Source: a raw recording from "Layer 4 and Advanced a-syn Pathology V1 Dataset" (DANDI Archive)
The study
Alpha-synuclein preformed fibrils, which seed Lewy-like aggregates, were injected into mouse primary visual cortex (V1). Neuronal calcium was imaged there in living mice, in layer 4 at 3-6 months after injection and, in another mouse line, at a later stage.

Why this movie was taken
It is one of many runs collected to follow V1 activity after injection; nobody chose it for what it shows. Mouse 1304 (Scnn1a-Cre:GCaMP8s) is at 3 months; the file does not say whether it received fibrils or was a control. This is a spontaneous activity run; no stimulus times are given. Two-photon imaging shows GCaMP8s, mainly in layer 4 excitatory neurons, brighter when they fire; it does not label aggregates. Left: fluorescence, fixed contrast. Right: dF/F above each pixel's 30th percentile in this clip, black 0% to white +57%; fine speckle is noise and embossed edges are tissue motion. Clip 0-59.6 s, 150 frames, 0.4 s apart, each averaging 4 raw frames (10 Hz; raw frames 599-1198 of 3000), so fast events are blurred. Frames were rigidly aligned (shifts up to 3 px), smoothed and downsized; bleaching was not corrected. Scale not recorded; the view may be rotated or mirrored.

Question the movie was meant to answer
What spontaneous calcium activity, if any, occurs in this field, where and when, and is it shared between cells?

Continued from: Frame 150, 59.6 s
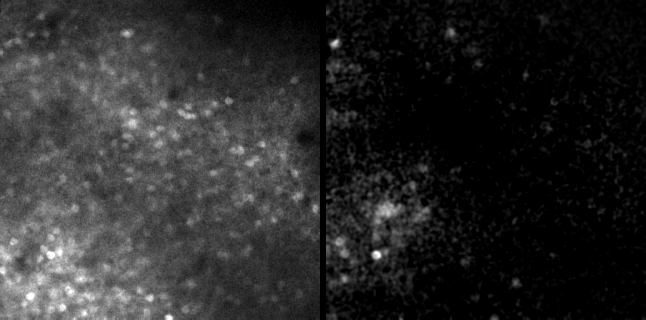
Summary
Layer 4 excitatory neurons receive thalamic input and excite one another; calcium entering during spikes brightens GCaMP8s. In this unstimulated minute, small, changing sets of cells fired over a neuropil signal that repeatedly rose and fell, often within about a second. Several left-side cells rose by 0.8 s. The broadest co-activation came at 5.6-6.4 s, led by two adjacent central neurons that declined together and fired again at 8.4 s. The haze surged at 13.2 and 16.0-16.4 s, the latter with an upper-left soma, and a near-silent trough followed at 20.8 s. At 27.2 s several separated somata rose together, then dimmed at different rates. The left cell was raised from about 34 s, with bursts at 37.2 and 41.6 s, and a lower-right soma joined at 37.2 s; both outlasted the haze and faded by 44-45.2 s. A low stretch at 48.4-52.8 s contained one neuron bursting above the lower cluster. The lower-right soma fired again at 55.2 s, and the clip ended with a local rise near the lower cluster. Common synaptic drive probably contributes to the shared rises. The field's signal also declined by about 8% between the first and last 20 s, so bleaching or drift may deepen late lulls.

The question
The movie answers this partly. Spontaneous activity is present: isolated somata in the central group, left side, lower cluster and sparse lower-right field rise and fall while neighbours stay near baseline. It is sparse, and membership changes over seconds, although individual neurons return (one central cell at 6, 27 and 36 s). Some is shared: more cells are active together at 6.0 s than chance alignment gives, and 27.2 s is the cleanest joint onset because the tissue is almost still. Three cells co-active at 41.2 s return at 47.2-47.6 s, though two of them join only weakly by 54.8 s. Other firing is independent of the haze (37.6, 51.2-52.8 s). The field-wide haze is probably largely neuropil activity: it swings by about a tenth within 0.4 s, does not follow measured lateral movement, leaves the resting somatic pattern intact, and similar swings occur in this mouse's other run and in two other mice. In layer 2/3 of mouse V1, neuropil fluctuations are coherent over at least 200 μm (PMC5519560). However, it also lifts vessel profiles, so out-of-focus light contributes, and focus or whole-image brightness changes are not excluded. Averaging to 0.4 s hides firing order, and the movie cannot show connections or any fibril effect.

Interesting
1. Some neurons stay raised through haze troughs (left cell, about 34-44 s; neuron above the lower cluster, 50.4-54.0 s). The jGCaMP8s signal halves in about 200 ms in mouse brain (PMC10060165), and both cells show renewed steps, so repeated spiking is more likely than slow indicator decay; slow calcium clearance remains possible. I am fairly sure of the persistence, less of its cause. Cell-attached recording with imaging, and comparing decay times between fibril and control mice, would test it.

2. The final activation is a patch of neuropil and nearby somata, while the central group stays below baseline (59.6 s). It could reflect clustered thalamic or recurrent input; a weaker lower-field rise at 50.4 s is a possible earlier example. Confidence is low to moderate: the event is cut off by the clip's end. The remaining raw frames, a structural red marker and thalamic axon imaging would show whether it recurs and is neural.

3. Lower-cluster cells are much brighter at rest, yet their largest relative rises are similar to those elsewhere (median about 9% versus 11% above the surroundings). This fits more indicator or better optical access better than cells that are silent, though raised resting calcium is not excluded. I am sure of the brightness, unsure of its cause. Calcium lifetime imaging, and later staining for phosphorylated alpha-synuclein matched to these cells, would separate the options.

